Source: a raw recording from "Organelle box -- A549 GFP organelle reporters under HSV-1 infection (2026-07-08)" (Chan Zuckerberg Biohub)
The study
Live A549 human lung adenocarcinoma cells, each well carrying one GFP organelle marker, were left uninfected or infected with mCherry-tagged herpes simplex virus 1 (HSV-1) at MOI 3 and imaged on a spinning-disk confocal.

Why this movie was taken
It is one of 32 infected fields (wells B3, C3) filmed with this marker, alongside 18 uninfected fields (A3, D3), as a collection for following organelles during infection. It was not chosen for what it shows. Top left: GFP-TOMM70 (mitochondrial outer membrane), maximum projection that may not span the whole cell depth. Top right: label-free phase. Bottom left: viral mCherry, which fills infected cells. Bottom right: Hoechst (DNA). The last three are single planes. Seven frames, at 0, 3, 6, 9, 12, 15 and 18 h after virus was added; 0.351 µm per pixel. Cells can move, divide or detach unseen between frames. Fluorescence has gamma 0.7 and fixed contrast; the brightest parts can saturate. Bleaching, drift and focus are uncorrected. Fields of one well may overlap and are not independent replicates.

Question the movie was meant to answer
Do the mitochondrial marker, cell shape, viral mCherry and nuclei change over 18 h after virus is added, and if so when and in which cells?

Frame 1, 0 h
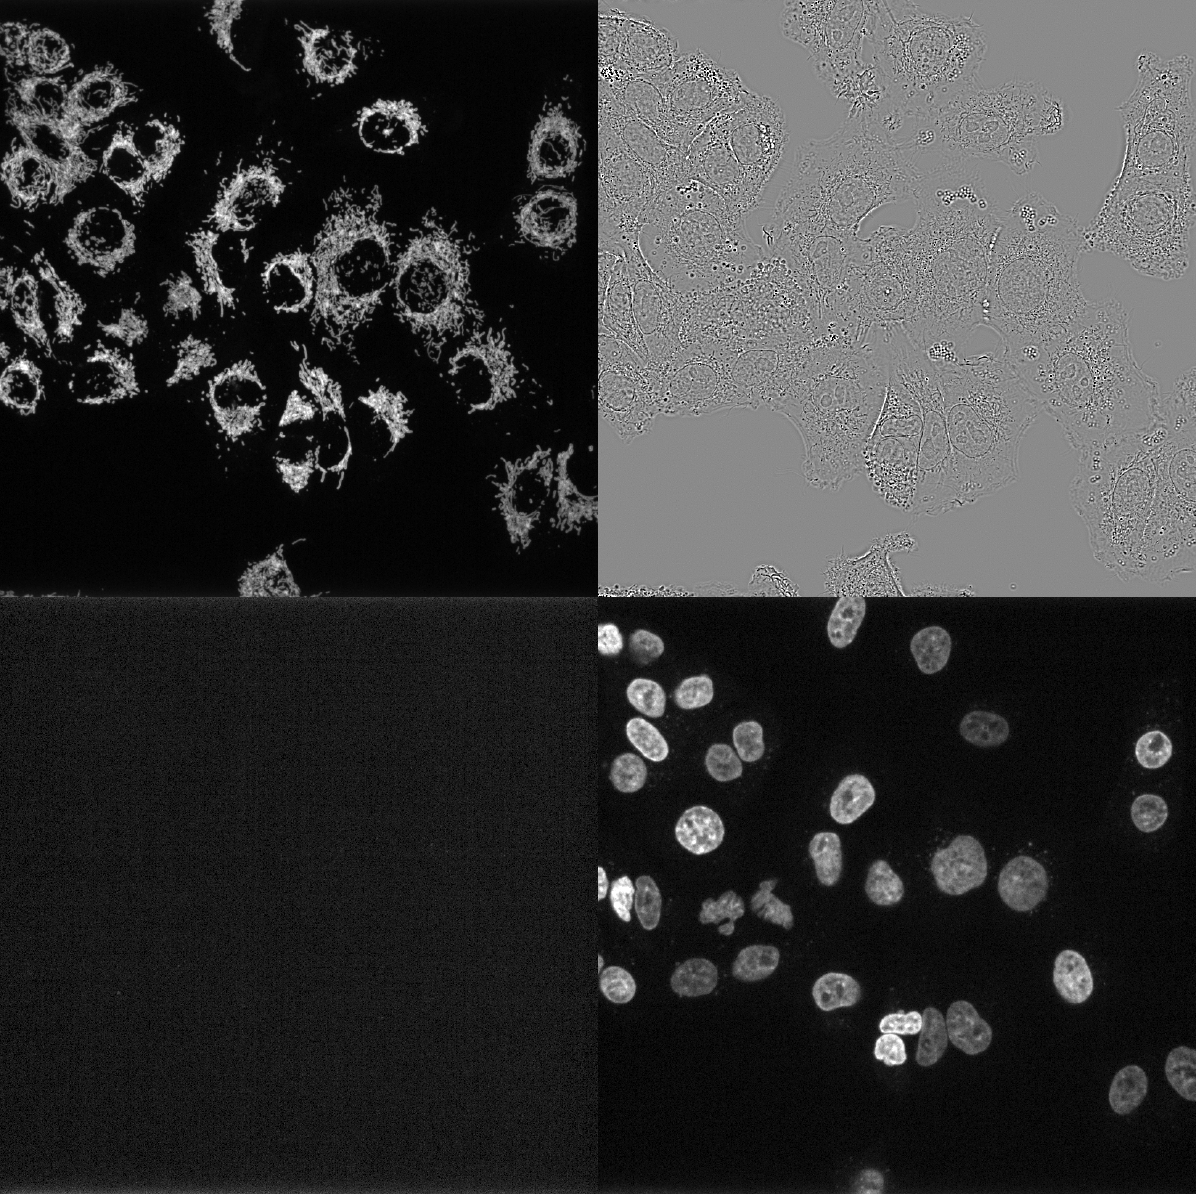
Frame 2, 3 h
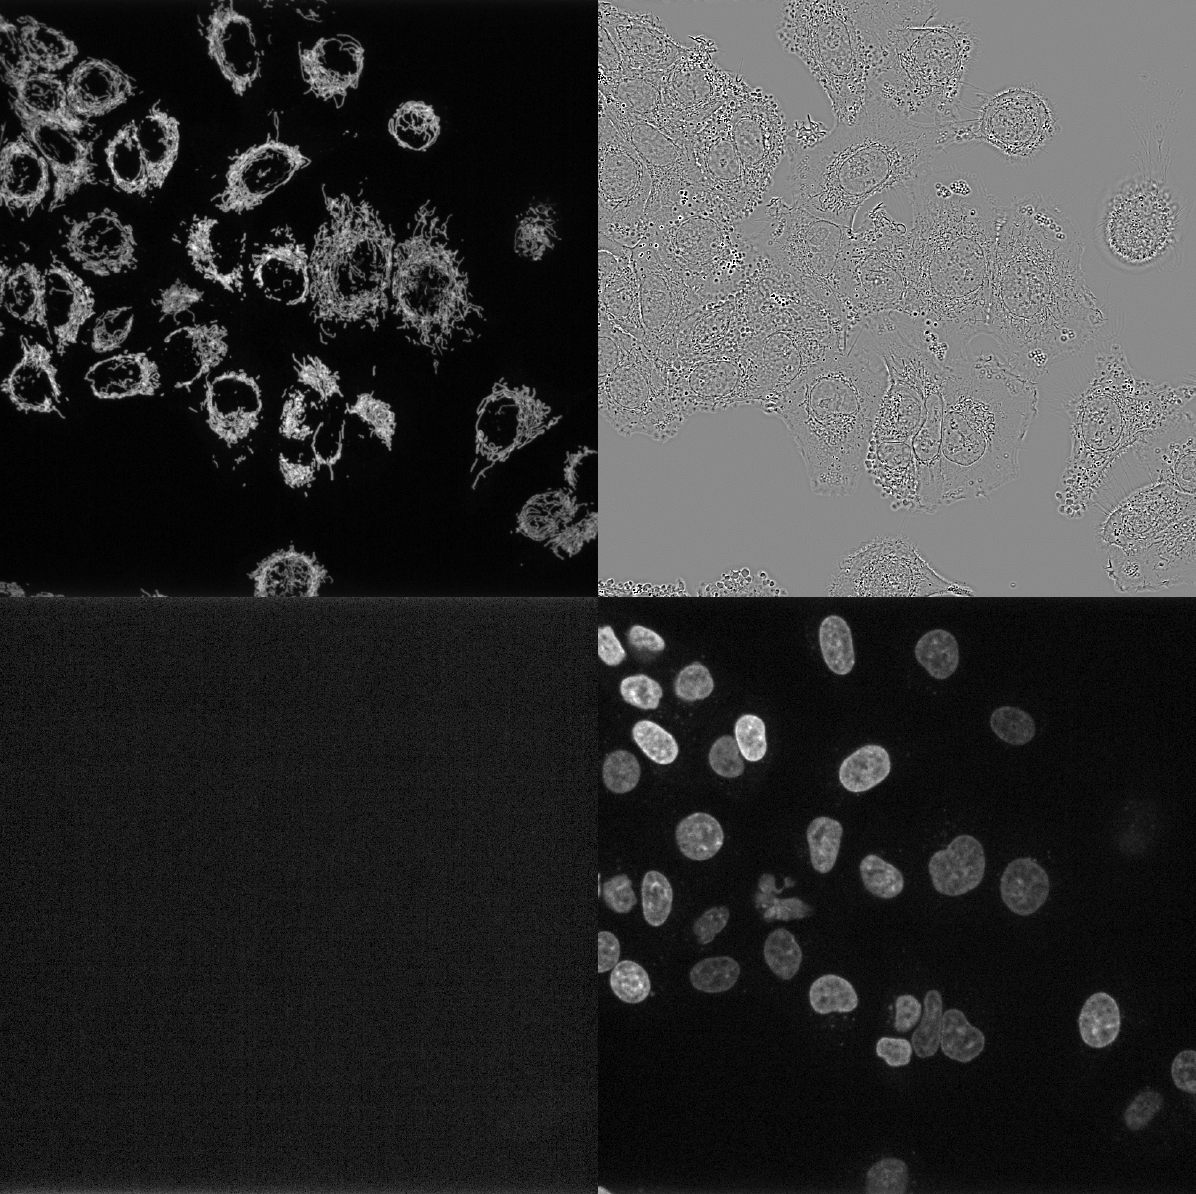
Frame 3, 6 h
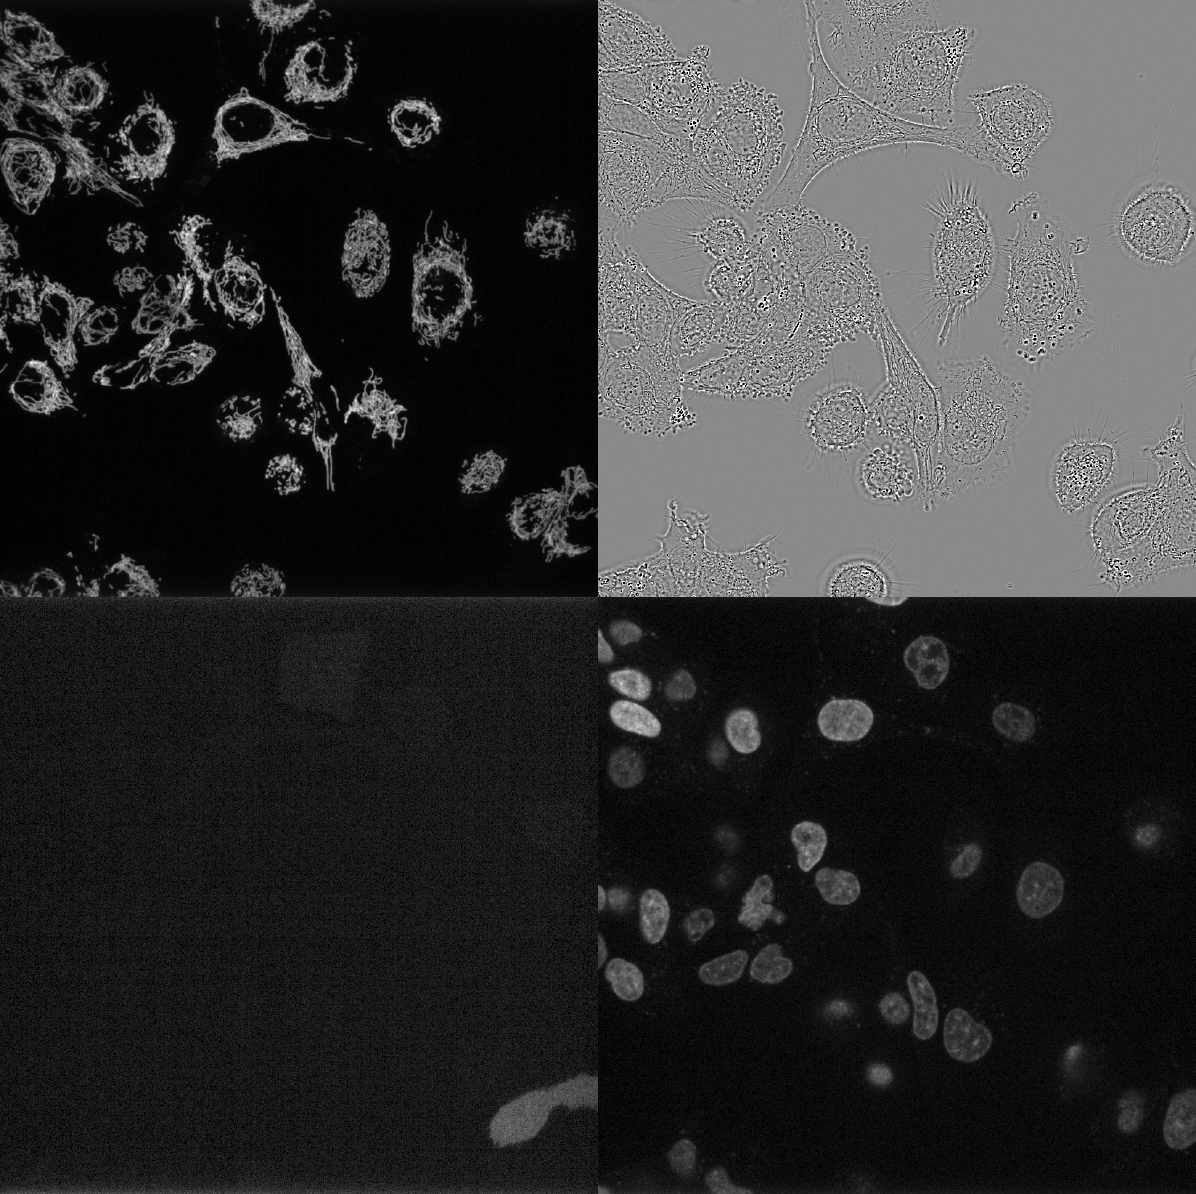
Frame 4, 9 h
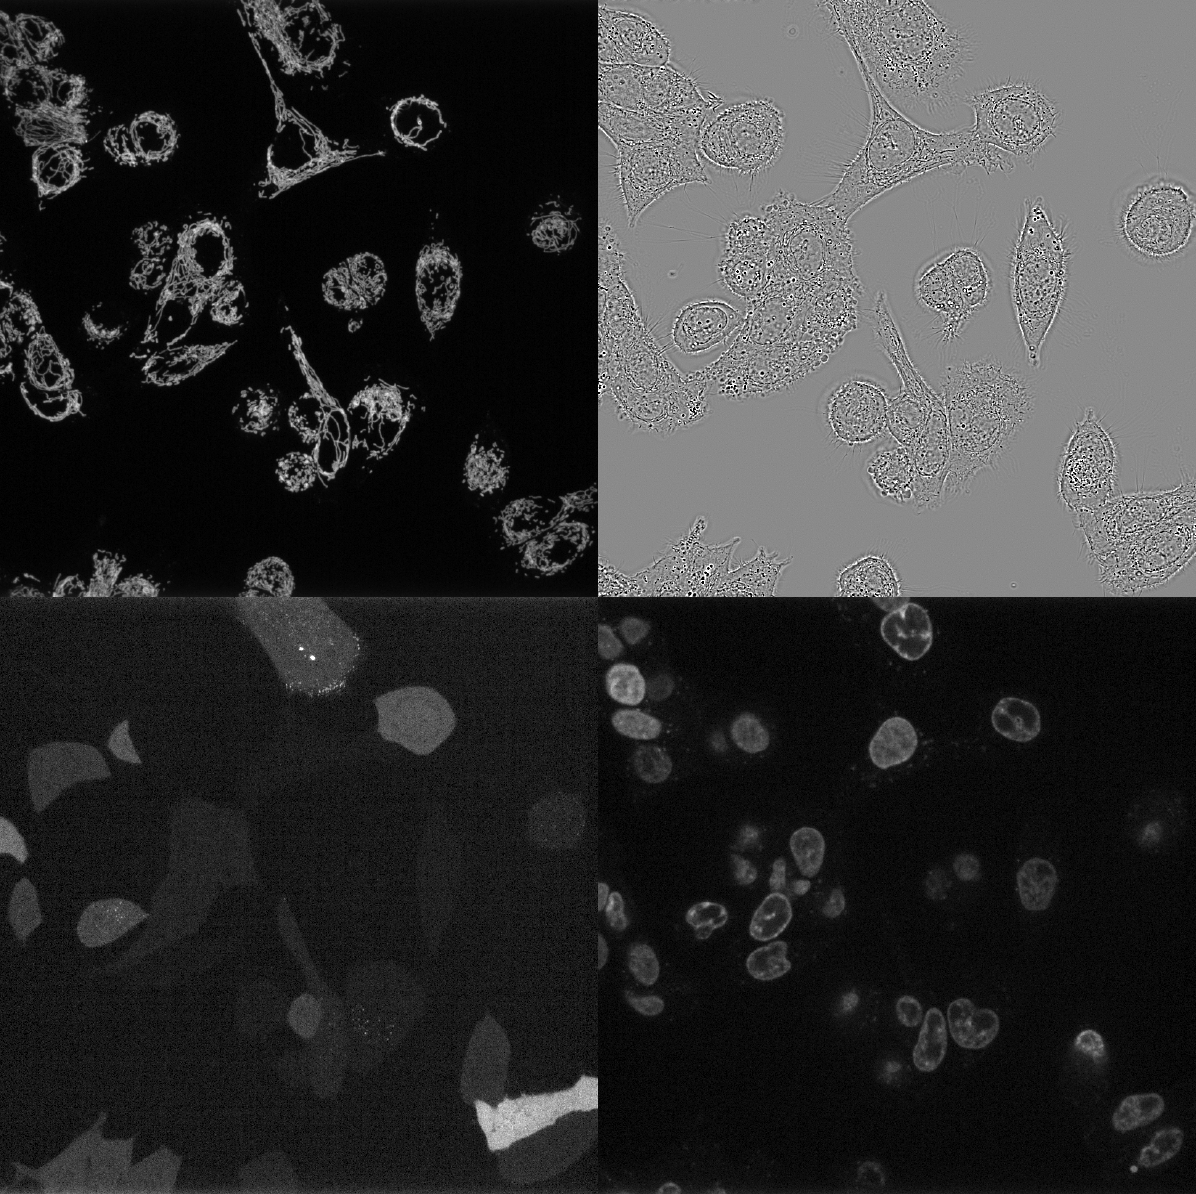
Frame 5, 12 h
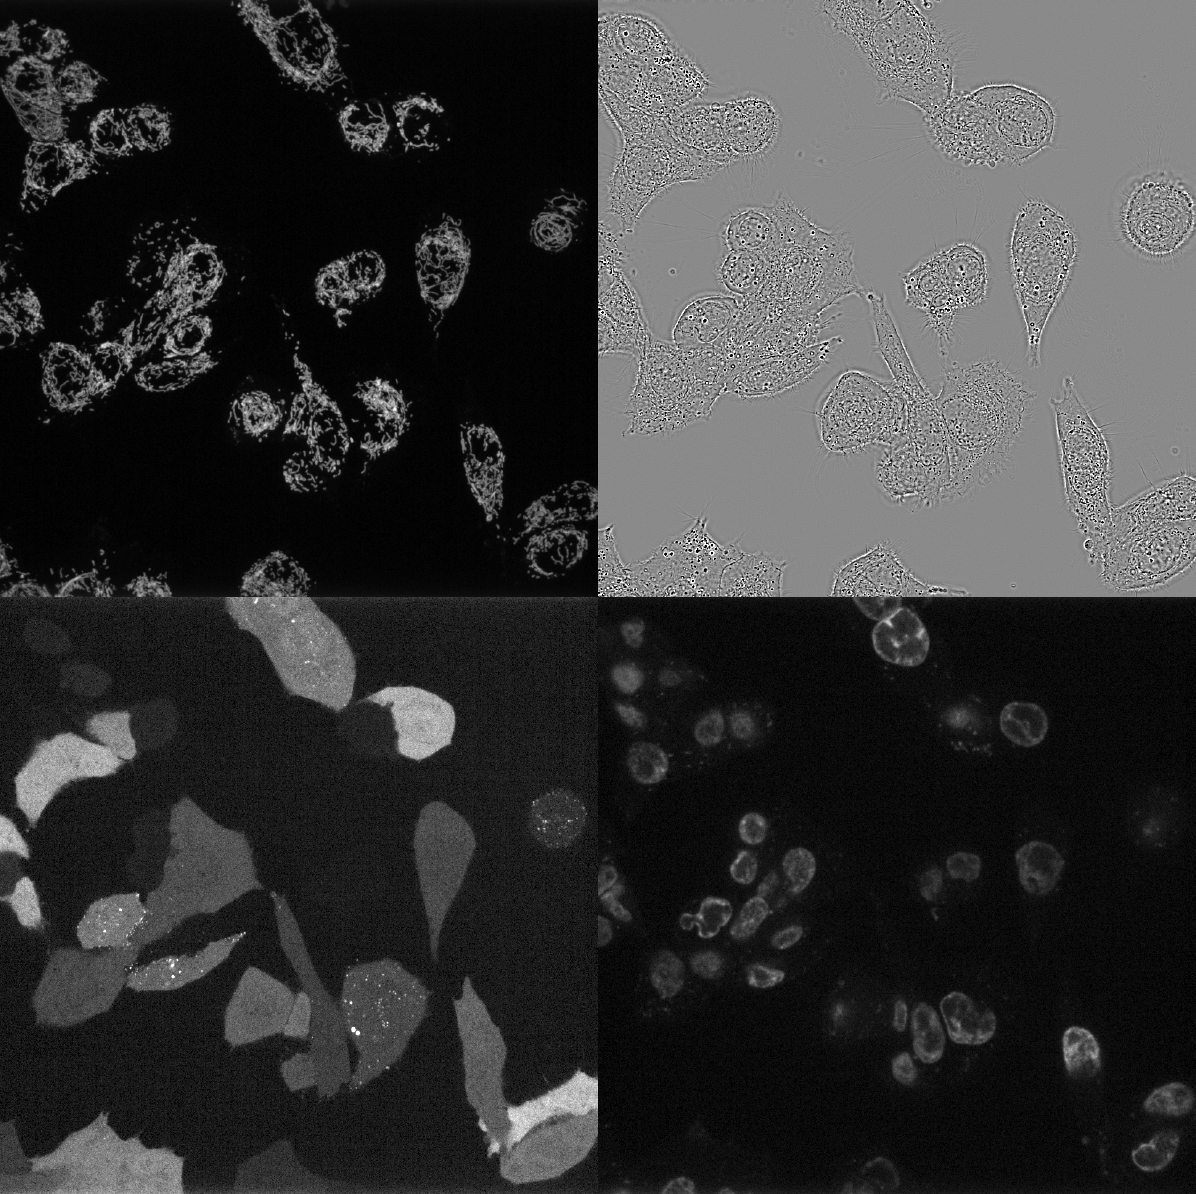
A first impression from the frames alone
Cells contract hours before the viral reporter is detectable. Covered area falls from about 66% to 50% between 3 and 9 h, and gaps open with retraction fibres while most contracting cells are still mCherry-negative. In the notes, uninfected fields keep spreading. HSV-1 entry and immediate-early products are known to act on cytoskeleton and adhesion. The breadth and the early start suggest either infection below the reporter threshold or a factor shared by all cells, such as inoculum components or signals from infected neighbours. The plateau after 9 h, just as mCherry spreads, is unexpected if viral protein load drives contraction.

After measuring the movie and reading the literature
Infected cells shrink before the viral reporter glows
In four of four fields given herpes virus, lung cells as a group begin pulling in their edges between 3 and 6 hours, while at most about a quarter of the cell area glows with the virus's red reporter; two of two uninfected fields keep spreading.

What is untested comes first: there is no mock or inactivated inoculum, drug arm or immediate-early stain, so the cause of the contraction cannot be settled from these films.

What is seen: in 4 of 4 infected fields (two wells) cells pull back, and in 2 of 2 uninfected fields (two wells) they keep filling in. In the chosen field covered area drops from 0.70 at 3 h to 0.62 at 6 h and 0.53 at 9 h, then levels near 0.50. Flat sheets part into rounded and spindle cells with retraction fibres. Nuclear counts do not fall. Infected fields vacate 4.5-12% of the view between 3 and 6 h; controls 0.5-1.2%.

The reporter comes later for most cells. At 6 h only 5% of cell area is clearly red in this field (5-23% in the others), rising to about half at 9 h, with none in controls. In this field 92% of the ground lost at 3-6 h is more than 21 µm from any red area. Among tracked reporter-dark cells, 42 of 111 shrank by over 15%, against 10 of 87 uninfected; 21 of 111 grew. So the claim is for the population: many, not all, cells contract first. The chosen field is the strongest; with cells at the frame edge excluded, the per-cell shift is slight in both B3 fields.

The likeliest cause is ordinary early cytopathic effect in cells infected below the reporter's threshold. All 24 early shrinkers still tracked at 18 h had turned red (34 at the start), and nuclear stain falls faster in infected fields at 3-6 h. Against a simple version: non-shrinkers turned red at the same rate, brighter cells did not shrink more, the nuclear change does not follow shrinkage cell by cell, and stain also fell early in one control. A shared factor such as inoculum or entry signalling therefore stays open. Signals from red neighbours are less likely: loss was clearly higher near them in 1 of 4 fields.

Could processing create it? Area comes from one phase plane and agrees with the GFP projection, at several thresholds and with controls treated alike, so projection is unlikely to explain it. The lead over the reporter does depend on the display's black point, gamma, single red plane and 3 h steps. Area per nucleus is approximate.

The nearest opened paper, PMC6249643, reports HSV-1 cytopathic effect in HeLa from 8-10 h, with no time point between 0 and 8 h. ICP0's action on microtubules (PMC2882321) and viral control of focal adhesions (PMC5215335) are candidate mechanisms; PMC10317221 favours late proteins. Only the 3-6 h timing in A549 remains new. The plateau needs no special explanation.

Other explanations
1. Factor shared by all cells in virus wells (inoculum components, attachment or entry signalling, medium or well handling), about 25%. For: vacated area is already above controls at 0-3 h (2.7-5.2% against 0.7-1.5%); no per-cell link to reporter; no mock control in the record. Against: retraction is larger at 3-9 h than at 0-3 h in 4 of 4 infected fields. Not excluded.
2. Paracrine signal from early reporter-positive cells, about 7%. Tested: share of covered area vacated at 3-6 h near (<21 µm) against far: 0.077/0.192, 0.105/0.127, 0.066/0.064, 0.156/0.088. Near exceeds far clearly in only 1 of 4 fields (B3_3). A diffusible signal from reporter-dark infected cells is not excluded.
3. Imaging stress or cell loss, about 2%. Against: identically filmed uninfected fields spread and divide; nuclear counts level.
4. Segmentation, focus, drift or projection artefact, about 1%. Against: phase (single plane) and GFP (projection) agree; thresholds agree; background texture constant.
Plateau: not strong evidence against viral load. Main loses 4-6% and regains 3-4% per interval after 9 h, the reporter lags, and contracted cells have little left to lose (inference).

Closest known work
Nearest: PMC6249643 (opened): label-free live imaging of HeLa with HSV-1-GFP, MOI 10, at 0, 8, 10, 12, 14, 16 h; cytopathic effect from 8-10 h. Same kind of effect. Different: cell line and MOI, no time point between 0 and 8 h, no per-cell comparison with reporter onset in the passages read. Left as new: only the 3-6 h timing in A549 and its lead over this reporter.
PMC5215335 (opened): pUL7-pUL51 stabilises focal adhesions; mutants smaller and rounder at 8 h, faster rounding at 16 h; fixed fibroblasts, wild-type-infected less affected.
PMC2882321 (opened): ICP0 reaches the cytoplasm of most Vero cells after 5 h and dismantles microtubules; candidate mechanism, cell area not in passages read.
PMC10317221 (opened): in HFFF, rounding attributed to late proteins; cuts against an immediate-early cause.
PMC5671993 (opened): reporter onset asynchronous by more than 3 h, mostly 100-300 min (Vero, MOI 5, CMV promoter); no shape measure in passages read.
PMC8310316 (abstract only): live-cell cytopathic-effect assay.

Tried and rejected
Cell loss: nuclear counts level. Threshold dependence: three thresholds agree. Phase-only artefact: GFP agrees. Pooled correlation of area with mCherry (rho 0.32-0.50) is partly between-field; within-field permutation gives 0.11-0.26. Weak reporter hidden by display: gain 4 and background subtraction find a few faint extra cells at 6 h and a trace at 3 h; signal clipped below the black point cannot be recovered. Paracrine test: near exceeds far in only 1 of 4 fields. Per-cell Hoechst link: none. Edge-excluded per-cell medians show area ratio 6/3 h of 0.76, 0.91, 0.95, 0.98 in infected fields against 1.04 and 1.04: clear in main, slight in B3_13 and B3_3; by that stricter set 15% (2/13) shrank in B3_3, no more than in control A3_2 (16%, 3/19). Not run: other 28 infected and 16 uninfected fields (movie limit).

